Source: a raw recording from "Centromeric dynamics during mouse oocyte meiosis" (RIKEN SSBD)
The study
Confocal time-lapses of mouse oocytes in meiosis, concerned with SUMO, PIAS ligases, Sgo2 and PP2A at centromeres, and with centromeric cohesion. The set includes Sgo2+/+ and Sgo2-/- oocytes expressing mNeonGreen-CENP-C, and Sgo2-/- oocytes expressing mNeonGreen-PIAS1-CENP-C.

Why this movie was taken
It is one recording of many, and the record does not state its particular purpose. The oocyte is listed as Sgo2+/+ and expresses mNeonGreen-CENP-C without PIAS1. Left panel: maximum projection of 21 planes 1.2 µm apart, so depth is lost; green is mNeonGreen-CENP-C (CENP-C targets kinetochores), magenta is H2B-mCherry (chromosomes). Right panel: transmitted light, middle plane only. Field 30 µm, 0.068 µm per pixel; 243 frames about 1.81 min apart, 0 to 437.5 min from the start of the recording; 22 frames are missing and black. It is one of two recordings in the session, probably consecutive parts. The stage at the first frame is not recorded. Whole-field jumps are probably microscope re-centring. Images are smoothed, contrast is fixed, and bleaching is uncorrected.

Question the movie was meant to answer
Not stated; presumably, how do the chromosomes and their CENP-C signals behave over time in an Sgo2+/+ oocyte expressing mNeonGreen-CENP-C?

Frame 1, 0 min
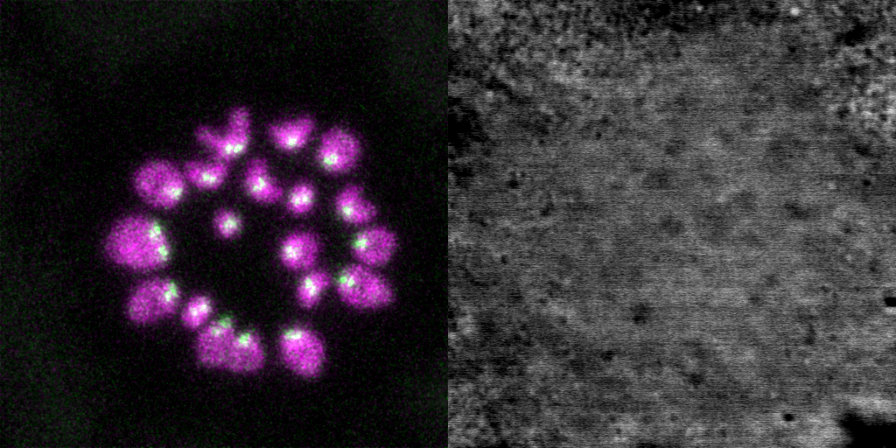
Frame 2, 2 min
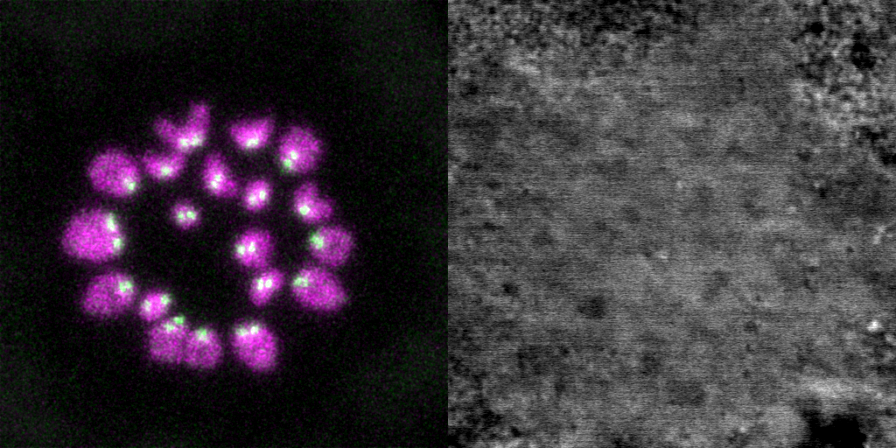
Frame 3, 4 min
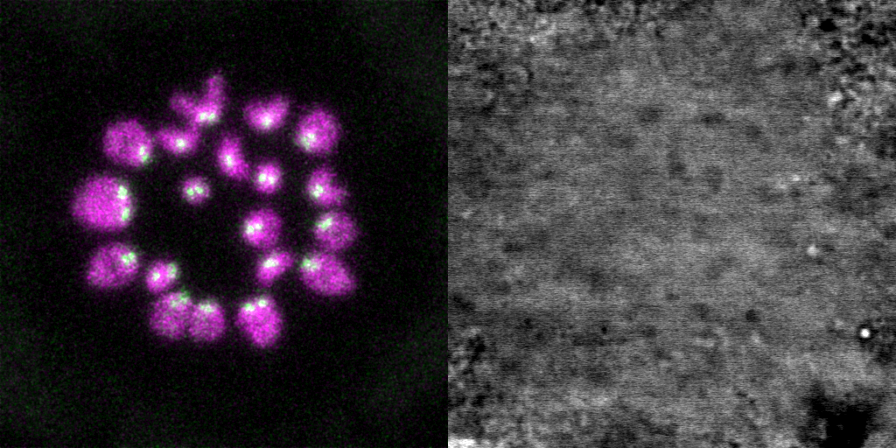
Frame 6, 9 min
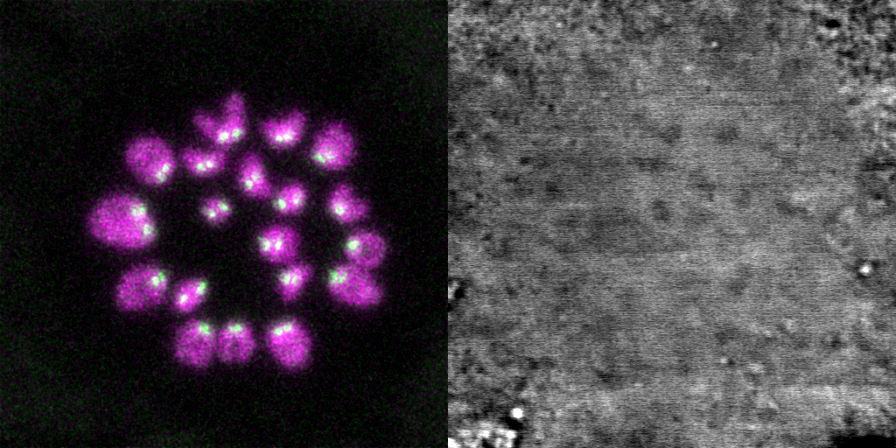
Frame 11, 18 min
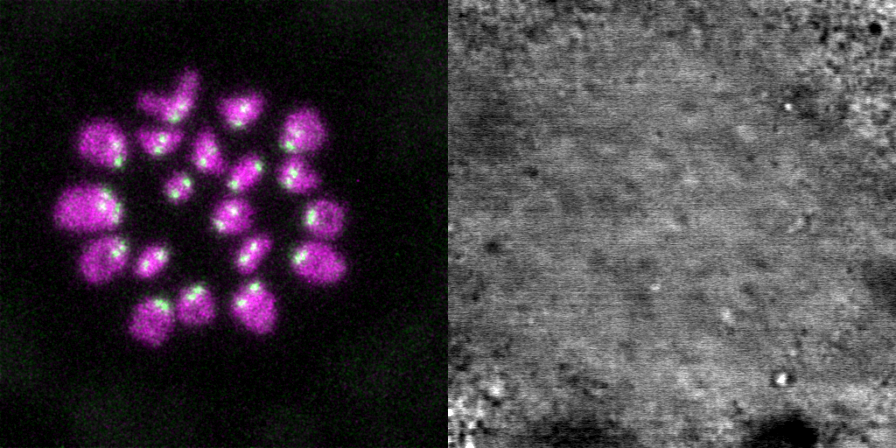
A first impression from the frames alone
One oversized body with about four CENP-C foci stays a single unit for more than seven hours. Seen: 19 bodies are countable early. The largest shows four foci by 20 min and is still one bright rounded unit with about four foci at 425-438 min, although other touching pairs come apart. Inference: it may be two bivalents, which would restore the expected 20. Persistent association through so much sliding suggests a physical link, such as a multivalent from a translocation or a connection between heterologous centromeres or rDNA regions. One large bivalent with resolved sister kinetochores is the main alternative, but it would leave the count at 19.

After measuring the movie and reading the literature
Two chromosome pairs look like one oversized body
In one mouse egg cell, the largest chromosome body has four centromere spots and about twice the usual DNA signal, so it is probably two chromosome pairs seen as one; a matching body is present seven hours later, but the flattened images cannot show whether the two are joined.

First, what could not be tested. The images are maximum projections, so two bivalents overlapping in depth look fused. No z-stack was available, the body was not tracked through the crowded middle of the movie, and the persistence of other neighbouring pairs was not measured. Whether the two parts are joined is therefore open.

What is seen, in one oocyte: a mouse oocyte should have 20 bivalents, each with two homologous kinetochores (established), yet only 19 bodies are separate in 14 of 15 early frame measurements. The largest has four CENP-C foci in two parallel pairs, detected as exactly four in 6 of 9 frames. The foci are as bright as other kinetochores. CENP-C focus signal is 1.9-2.1 times, and projected H2B 2.1-2.4 times, the median body, and the whole cell has about 40 foci (38-43). The simplest reading is two bivalents. A single giant bivalent with split sisters is unlikely, although L2 has a two-focus body with 2.17 times the median H2B, so H2B alone would not decide it.

Near the end, a body in the corresponding place is again about twice its peripheral neighbours in frames 233-238, but 1.56 times in frame 243, and six nearby frames did not resolve it. Three to four foci are visible. Between about 100 and 400 min identity rests on place and brightness by eye.

For a link: the outline looks single in both views, while a touching pair parts by frame 6. Against: in L2, from the same session, a four-focus body came apart into a bright two-focus body and a neighbour, so overlap alone can produce the appearance. Merged neighbours in Sgo2-/- L6 reach the same ratio of about 2, so size and content cannot tell joined from touching. Other outer bivalents also seem to keep their places. In that same Sgo2-/- oocyte, once all 20 bodies resolve, the largest is only 1.44 times the median. So 0 of 2 testable other oocytes keep such a body.

Part 2 of the recording shows anaphase I with a long-armed laggard. A joined pair could cause this, but it was not traced to the big body, and L2 also has a laggard.

I put overlap without a link at about 55% and a link of any kind at about 40%. The source paper could not be found. The nearest known results, multivalents in fixed meiotic cells, were judged on abstracts only; no paper was opened.

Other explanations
1. Two unlinked neighbours overlapping in depth: about 55%. For: maximum projection over about 25 µm; the L2 counter-example; slow exchange of neighbours at the periphery (by eye). Against: looks single at both ends of the recording. How long other neighbouring pairs stay together was not measured.
2. One large bivalent with split sister kinetochores: about 3%. Against: normal focus brightness, twice the CENP-C signal, about 40 foci. L2 does have a bright two-focus body at 2.17x median, so a high projected H2B ratio alone does not prove two bivalents.
3. Robertsonian trivalent: about 1%, part of the linked total. Against: four foci; the whole-cell count (38-43) is too imprecise to tell 39 from 40.
4. Saturation or bleaching: unlikely. Saturated pixels are 747 in frame 1, 323 in frame 13 and 0-31 in later sampled frames, and comparisons are within a frame.

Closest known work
No paper was opened; these are judged on search abstracts only, so the comparison is a lead and not a test. Nearest: PMC5701293 (not opened): quadrivalents in mouse spermatocytes double-heterozygous for Robertsonian chromosomes. Same: a unit of four chromosomes. Differs: male, fixed pachytene, known rearrangement. PMC5167775 (not opened): quadrivalents in a boar with a reciprocal translocation; other species, pairing stage. PMC4624946 (not opened): oocyte loss with asynapsis in mice, including translocations; prophase only. PMC4507009 (not opened): live tracking of single chromosomes in aged mouse oocytes; bivalents splitting, the opposite defect. Left as possibly new: two bivalents moving as one in a live oocyte, if the link is real. Eight searches returned no such live record.

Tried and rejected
Watershed body counts in L2 varied from 11 to 23 and are not used; in Sgo2-/- L6 they varied from 17 to 20. A first focus filter over-detected at 42-130 and was replaced. A blurred H2B peak did not single out the big body early in L7 (top value 1.13-1.24, close to other bodies), so the early excess is mainly area. A heritable quadrivalent shared by L2 and L7 was considered and not supported: the L2 four-focus body came apart, and it is not recorded whether the two oocytes share a mother. L2 has a lagging dyad from the upper right, where its bright body lay, but it was not traced. Not run: frame-by-frame tracking, persistence of other neighbouring pairs, 3D.

